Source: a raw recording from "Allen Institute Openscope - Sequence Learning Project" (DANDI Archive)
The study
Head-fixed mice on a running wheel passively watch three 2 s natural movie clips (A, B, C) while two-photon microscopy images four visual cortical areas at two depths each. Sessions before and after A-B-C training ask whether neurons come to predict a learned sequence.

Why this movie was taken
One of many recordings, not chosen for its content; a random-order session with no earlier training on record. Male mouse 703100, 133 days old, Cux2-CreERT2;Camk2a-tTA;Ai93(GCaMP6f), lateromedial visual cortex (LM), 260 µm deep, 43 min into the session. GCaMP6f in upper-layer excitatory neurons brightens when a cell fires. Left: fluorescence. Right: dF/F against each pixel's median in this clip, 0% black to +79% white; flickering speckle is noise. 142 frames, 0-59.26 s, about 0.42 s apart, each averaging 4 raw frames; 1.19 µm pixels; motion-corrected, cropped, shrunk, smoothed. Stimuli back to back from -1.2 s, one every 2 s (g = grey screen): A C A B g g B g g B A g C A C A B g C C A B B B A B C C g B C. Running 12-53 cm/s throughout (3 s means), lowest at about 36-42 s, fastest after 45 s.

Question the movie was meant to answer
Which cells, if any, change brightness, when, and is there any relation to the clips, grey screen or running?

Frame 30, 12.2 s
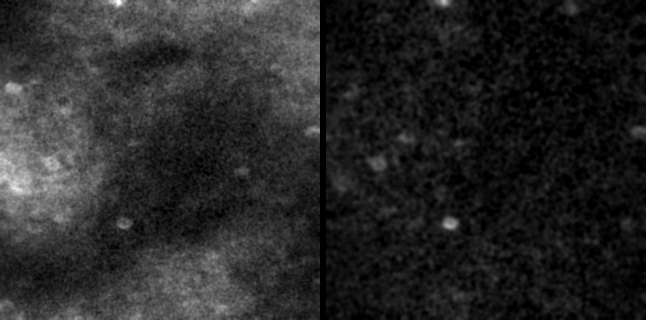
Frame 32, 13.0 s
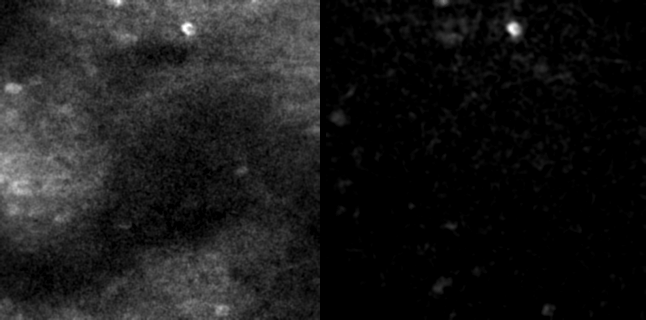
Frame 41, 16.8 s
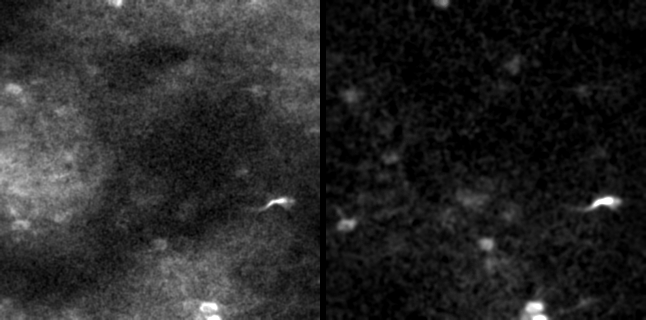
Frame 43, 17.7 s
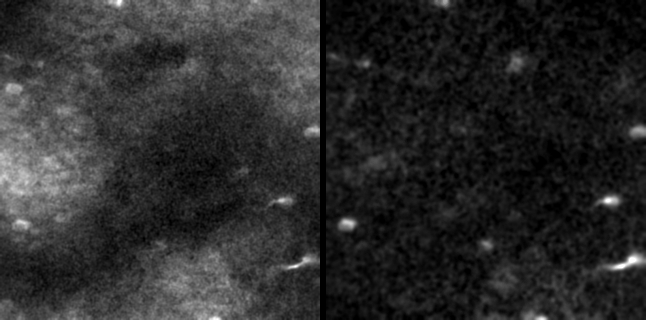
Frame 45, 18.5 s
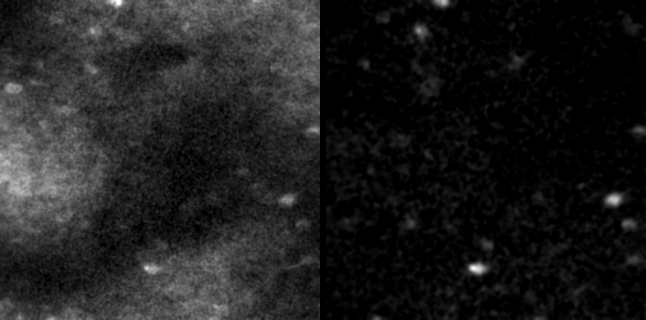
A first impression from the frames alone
Grey-onset firing may depend on which clip came before: strong after B, weak or slow after A, absent after C. Seen: this soma is bright within about 0.6 s of grey after all three B-to-grey switches (7.1, 13.4, 33.2 s). After A it rises only weakly at 21.0 s and is strong by 22.3 s. After C (54.8 s) it shows no clear burst. The notes counted the last case as a miss, but all five outcomes fit an ordering by the preceding clip. It shows no such burst when B is followed by another clip, so B offset alone does not explain it. Inference: the cell may respond to the conjunction 'B content, then nothing', such as an afterimage-like or contrast-removal response to B's last frames. Chance, slow adaptation or loss of responsiveness late in the clip fit as well, with one switch each for A and C.

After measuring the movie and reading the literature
Grey-screen neuron's apparent memory of the preceding clip
One neuron in a mouse visual area brightened at four of five changes from a film clip to a blank grey screen, but one minute of recording cannot show that its response depends on which clip came before.

One soma at the lower left edge brightens at 4 of 5 clip-to-grey switches: by about 50-70% within 0.4-0.7 s after B (3 of 3), slowly to 49% after A (1 of 1), and not clearly after C (0 of 1). The early order B>A>C held in 9 of 9 analysis settings. It is not motion or a repeated frame. Averaging blurs latency to about 0.4 s, and the display clips the brightest pixels, but neither creates the bursts. The short excerpt could create the ordering, because A and C have one switch each.

The decisive test, repeated switches from each clip at matched time and running, cannot be run here. What can be tested does not establish a clip effect. For any clip difference the exact permutation probability is 2/20 early, 6/20 for peak and 12/20 over the whole grey period, where one B response falls below A. The single C switch is also the only late one, at 49 cm/s against 21-29 for the rest. Of the six B-to-clip controls, five fall after 42 s, when the cell is silent throughout.

The cell also fires where 'B, then nothing' does not predict it: in a second grey (10.5 s), across a grey-grey boundary (13.4-16 s), and in clip C at 2 of 2 grey-to-C changes, against one weak response in six after a clip. It was active in 21 of 28 slow-running grey frames and 0 of 85 frames of clips that followed clips.

My reading is a grey-preferring cell with a variable response. Supporting it, 17 of 20 responsive grey ROIs across the movies both answered and failed after the same clip, so a single failure means little. Against it, this cell was not among those 17, and grey preference does not explain the C-after-grey bursts. Fast running is not shown to be the cause: only 4 of the 49 fast frames are grey, and V1 and PM grey ROIs respond at 34-40 cm/s. Why this cell failed after C is untested, and all claims about it concern one cell.

The dataset record returned no such result and no source paper was found. The nearest known work, PMC10849505, reports about 10% grey-selective V1 layer 2/3 cells, some peaking about 300 ms after grey onset, with slow session change as a complication. Stimulus-specific offset responses are known in auditory cortex, and mixed running tuning across visual areas. What is left as new is an unproven history dependence in one LM cell.

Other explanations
1. The preceding clip's content sets the grey response. For: early order B>A>C; the stable 3 of 3 after B. Exact permutation: 1/20 for that order, 2/20 for any clip difference early. Against: 12/20 over the whole grey and 6/20 for peak, post hoc, one A and one C switch. About 0.12.

2. 'B, then nothing' or afterimage (a form of 1). For: 0 of 6 B-to-clip changes gave a burst. Against: 5 of those 6 are at 42.8 s or later, when the cell is silent throughout, leaving 1 informative control; bursts also followed A (1/1) and occurred with no B offset (10.5, 24.0, 35.7 s). About 0.05, included in 1.

3. Grey opens an excitable window, or C drives the cell only after grey. For: C after grey 2/2, after a clip 1 weak of 6; 7 of 25 after-grey clip frames active against 0 of 85 other clip frames. Against: B after grey gave no new burst in 3 of 3; GCaMP decay fills some after-grey frames; before 38 s only 2 C-after-clip trials. About 0.2.

4. Fast running silences it. For: the four responsive switches at 21-29 cm/s, the silent one at 49. Against: a single grey switch, and other grey ROIs respond at similar speed. A variant of the best explanation, untested.

5. Motion, focus, neighbour bleed. Against: checks. About 0.02.

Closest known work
Nearest: PMC10849505 (opened at passages), mouse V1 layer 2/3 two-photon sequence study. Same: 129 of 1368 (9.4%) and 154 of 1500 (10.3%) cells are grey-selective; a subpopulation peaks about 300 ms after grey onset; a decoder could often tell which sequence a grey period came from, with slow within-session change considered as the reason. Differs: V1, gratings, 0.8 s grey, no movies, no single-cell test of the clip before grey. Left as new: only the unproven preceding-clip or C-after-grey dependence in one LM cell.

PMC8057817 (opened): mouse auditory cortex, OFF responses to different sounds in nearly orthogonal subspaces, so offset firing specific to what ended is a known kind. Differs: sound, population level.

PMC8967903 (opened): cells tuned positively and negatively to running in all visual areas studied, including LM. Differs: no clip-to-grey test.

PMC7237886 (opened) and PMC8397750 (opened): grey periods between gratings, and before movies; the passages read do not test this.

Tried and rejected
- Motion, duplicate frames, brightness drift: rejected as causes.
- Residual response after C (z up to 4.3): depends on neuropil subtraction, so not claimed.
- Running as an established cause, from 0 of 49 fast frames active: withdrawn, since only 4 of them are grey, from one switch, and other grey ROIs respond while running fast.
- Same soma in the day-139 training movie: field registers, no identifiable active soma.
- Other B-to-grey ROIs: (31,186) fires after 2 of 3 B-to-grey switches but also at 38.2 and 39.5 s in C and A; (157,21) is weak and also fires in clips.
- Preceding-clip effect in PM: 0 of 2 significant.
- Fewer active ROIs at the C switch (1, against 3-11 at the others): one trial, suggestive of a general state only.

